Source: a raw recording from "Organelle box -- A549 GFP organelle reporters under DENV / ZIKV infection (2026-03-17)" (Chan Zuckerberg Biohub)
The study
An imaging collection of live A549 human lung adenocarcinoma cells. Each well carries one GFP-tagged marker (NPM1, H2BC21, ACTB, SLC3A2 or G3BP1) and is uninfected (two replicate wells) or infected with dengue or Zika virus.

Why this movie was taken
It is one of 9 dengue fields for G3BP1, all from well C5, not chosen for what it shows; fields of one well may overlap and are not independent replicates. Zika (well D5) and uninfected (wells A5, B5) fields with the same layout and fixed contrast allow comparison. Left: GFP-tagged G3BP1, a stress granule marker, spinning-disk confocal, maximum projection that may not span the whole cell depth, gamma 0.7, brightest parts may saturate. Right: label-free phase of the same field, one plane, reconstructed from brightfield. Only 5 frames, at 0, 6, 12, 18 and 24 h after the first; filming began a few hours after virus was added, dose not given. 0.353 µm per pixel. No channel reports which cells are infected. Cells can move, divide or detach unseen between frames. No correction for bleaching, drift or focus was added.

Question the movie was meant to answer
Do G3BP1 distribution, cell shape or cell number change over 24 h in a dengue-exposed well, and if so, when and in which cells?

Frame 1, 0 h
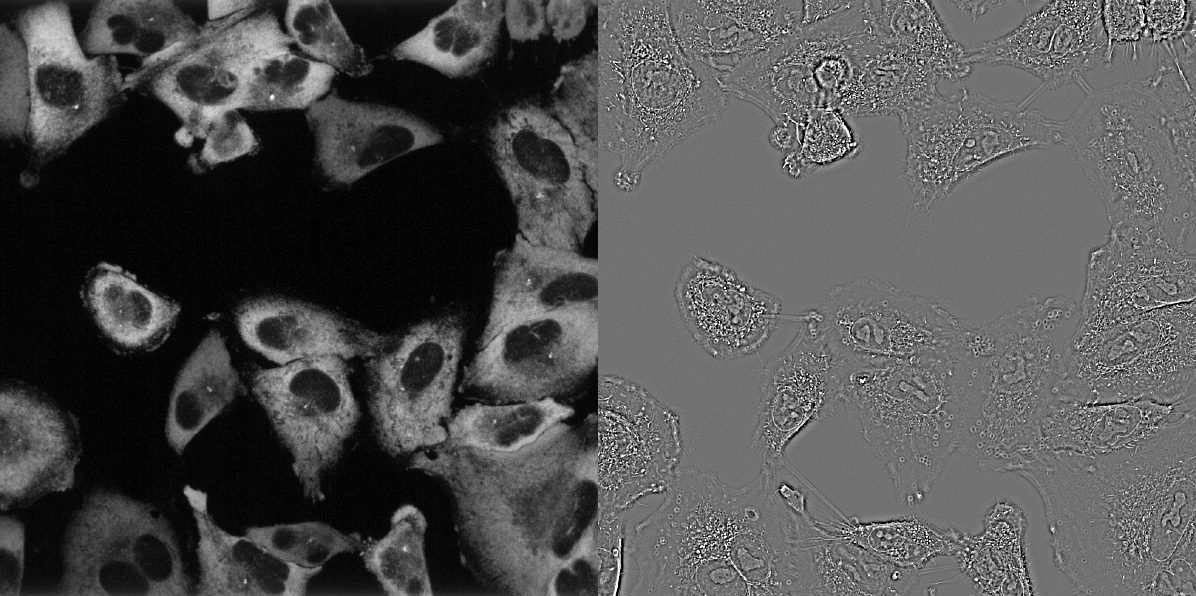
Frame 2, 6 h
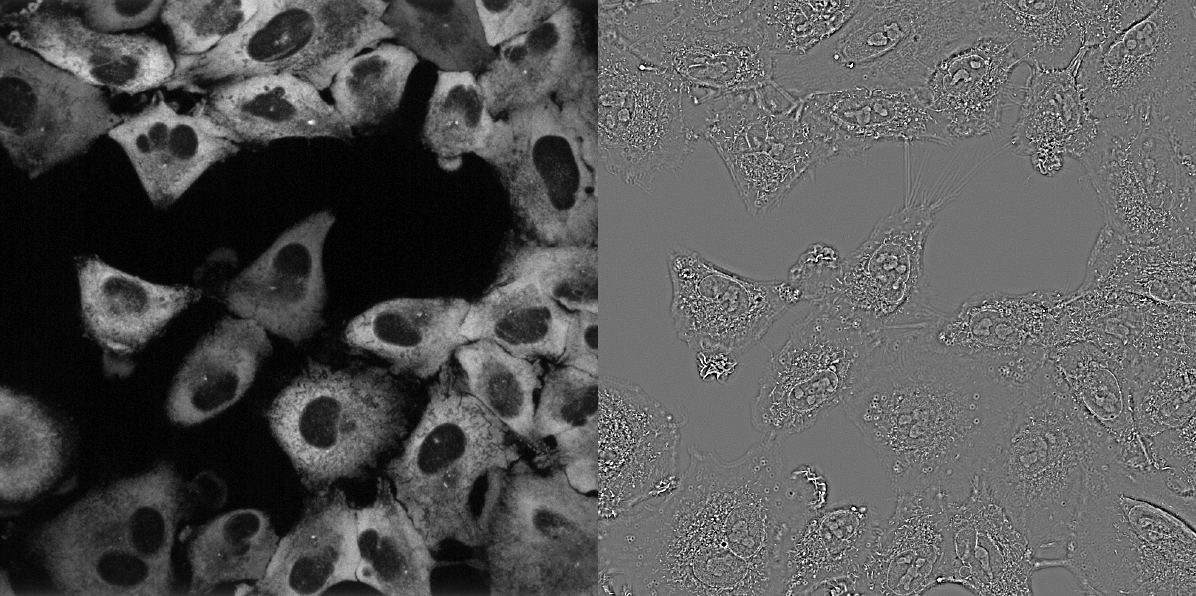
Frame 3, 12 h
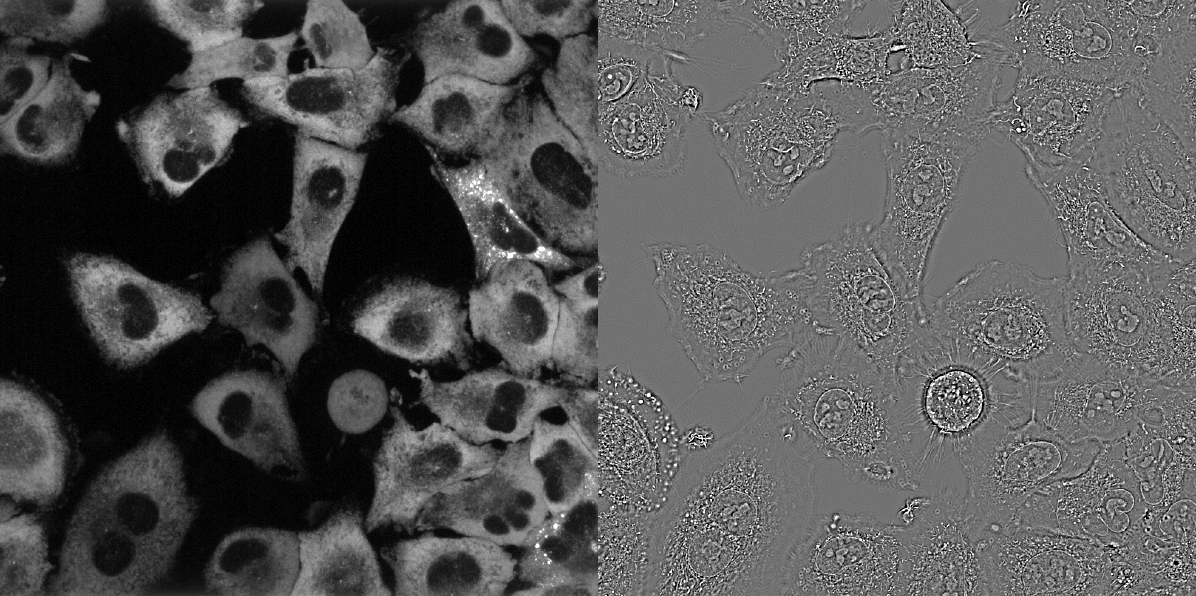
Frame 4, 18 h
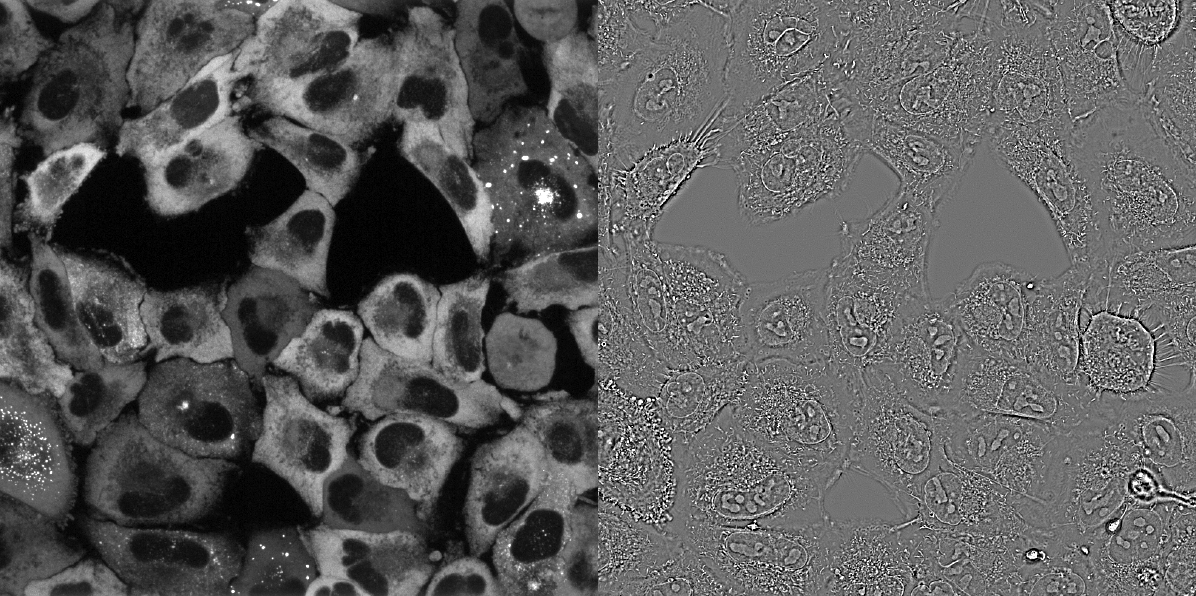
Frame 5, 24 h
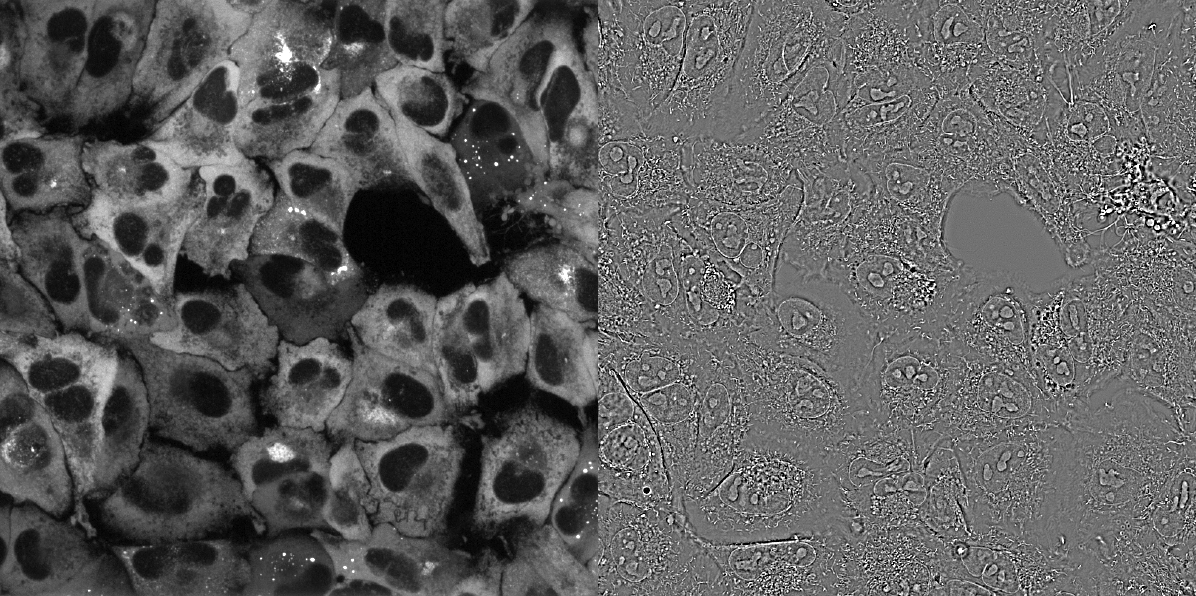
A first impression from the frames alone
Nuclei bend around a juxtanuclear zone in some cells, and in a few of these G3BP1 condensates lie in the concavity. Seen: several nuclear voids are kidney- or crescent-shaped and wrap around a patch of differently textured cytoplasm. At 18 h one such cell has a bright G3BP1 focus inside the concavity, and at 24 h the J-shaped nucleus curves around a zone holding a cluster of puncta. Established: flaviviruses remodel juxtanuclear ER and the cytoskeleton, and nuclear indentation by a perinuclear replication compartment has been described, notably for Zika. Inference: nuclear bending could be a label-free hint of which cells are infected, including diffuse cells that might be infected but suppressing granules. A549 nuclei are often irregular, and a centrosome or Golgi can also indent a nucleus, so this is only a candidate.

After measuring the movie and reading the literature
Bent nuclei are common with or without virus
Kidney-shaped nuclei occur in the dengue-exposed lung cells (51 of 151 measured outlines) but nearly as often in uninfected ones (44 of 159), so a bent nucleus does not show which cell is infected; whether bending goes with protein clumps inside infected wells stays unsettled.

Tests that came out against the idea or could not be run: concave nuclei are not significantly commoner in dengue (51/151 outlines) than uninfected fields (44/159) at 12-24 h in the primary segmentation, and do not rise in dengue with time (21/61 early). Condensates do not demonstrably gather in the hollow (excess in 17 of 31 dengue cells, p = 0.085). No infection marker exists, and I did not track whether bending precedes condensation.

What is seen: most named nuclei are bent as described. The J-shaped nucleus at 24 h is clearest, curving around a compact textured body in phase with puncta mainly at its outer edge. The 18 h cell with the bright focus is only shallowly flattened. Uninfected cells show the same kidney and lobed shapes facing a paler zone with a small focus, and the main movie has them from 0 h.

What differs between wells is condensation: 48/151 dengue and 23/36 Zika outlines against 14/159 uninfected. Whether condensate-bearing cells are more often bent remains unsettled. In one Zika field, 11/21 with many peaks were concave against 1/15 without. In dengue the answer turns on outlining: 13/29 v 38/122 (p = 0.19) in the primary segmentation, 19/27 v 43/112 (p = 0.004) when puncta are removed first. Inspecting that second set showed roughly a third of its concave outlines were merged lobes, two nuclei, or misses, and only about five of 64 had a clump in the hollow. A second-segmentation excess over uninfected is borderline (62/139 v 46/137, p = 0.065; 0.027 at one of three cut-offs).

The data form matters. A maximum projection can lay cytoplasm or granules over or under a nucleus and so bite a rounder void; gamma and saturation shift outlines; six-hour gaps prevent sure tracking; repeated cells and one well per virus make p values optimistic. In the J cell the phase image, a separate plane, also shows the bend, so that one is not a projection effect.

The best account, inferred, is normal A549 irregularity around a probable centrosome/Golgi zone, plus infection-associated condensates. The nearest opened paper, PMC8699624, already reports bean-like nuclei beside Zika viroplasms, with dengue slower; vimentin can bend A549 nuclei without virus. What is left as new is only the unproven link with G3BP1 condensates. Blinded outlines, tracking and NS3/dsRNA staining would test it.

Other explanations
1. A flavivirus replication compartment bends a subset of nuclei, diluted by baseline irregularity: about 25%. For: bean-like nuclei beside the Zika viroplasm in print; compact juxtanuclear bodies in the J cell and one ZIKV_1 cell at 18 h; Zika 11/21 v 1/15 concave with and without >=10 peaks. Against: no significant excess per well in the primary segmentation, no rise in dengue, dengue viroplasms reported mature only at 48 h. The needed test, NS3/dsRNA staining, cannot be run.
2. Outline artefact creates the dengue condensate association: about 60% as its source. For: p is 0.19-0.39 by peak count in the primary segmentation but 0.004-0.017 once puncta are removed; about a third of audited concave outlines are merges or misses. Against: Zika shows it in the primary segmentation.
3. Crowding or generic stress bends nuclei without virus: about 10% as main cause. Against: the uninfected fraction does not rise as fields fill (16/60 early, 44/159 late). Vimentin can cause A549 nuclear dysmorphia under TGF-beta; untestable here.

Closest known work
Nearest: PMC8699624 (opened): in Zika-infected SNB19 cells at 24 h the nucleus is 'typically distorted into a concave bean-like shape' beside the ER viroplasm; DENV-2 forms similar viroplasms, mature at 48 h. Same: concave nucleus around a juxtanuclear zone. Differs: fixed and virus-stained; no G3BP1 condensates in passages read. Text cites Figure 1a-e,h; not viewed. Left as new: only the unproven link between concavity and G3BP1 condensates in live A549 cells.
PMC13288479 (opened): West Nile and Zika replication vesicles cluster on one side of the A549 nucleus at the MTOC; G3BP1 stress granules in about 30% of West Nile infected cells at 24 h. No nuclear bending or dengue in passages read.
PMC10754076 (opened): perinuclear main replication compartments, with comparable perinuclear regions in uninfected cells; no nuclear-shape result in passages read.
PMC11647624 (opened): vimentin lies at nuclear concavities in MDA-MB-231; its loss largely prevents TGF-beta-induced dysmorphia in A549. A virus-free cause.
PMC9640912 (opened): live dengue reporter, perinuclear ER signal rises over 20 h; shape not its topic.
PMC10766649 (opened): SUN2 and cytoskeleton in flavivirus replication, incl. A549; no nuclear-shape match in passages read.
PMC13517270 (opened): Zika NS3 compartment; no match for distortion terms.
PMC6613768, PMC4081823 (not opened; abstracts): Zika changes stress granule protein distribution; G3BP1 in dengue.

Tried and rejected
A void segmentation against local brightness missed dim cells and outlined cracks; replaced. A first condensate score flagged 46/78 early uninfected nuclei and was discarded as non-specific; the focus-to-concavity angle showed no preference (within 45 degrees: uninfected 0.38, dengue 0.32, Zika 0.25). Checks (array error) and 37 (no output) were redone (34, 39). Phase texture in the concavity was lower, not higher, in dengue (1.12 v 1.20 uninfected, p = 0.04), and not significantly higher in Zika (1.44, p = 0.06). My earlier statement that condensate pixels favour the concavity failed a per-cell test (p = 0.085, 0.40). A filter meant to drop merged nuclei removed only 3 of 139 dengue outlines, so it did not solve the merging. Not done: blinded hand outlines, tracking of single cells to ask whether bending precedes condensation, and any stain for infection.

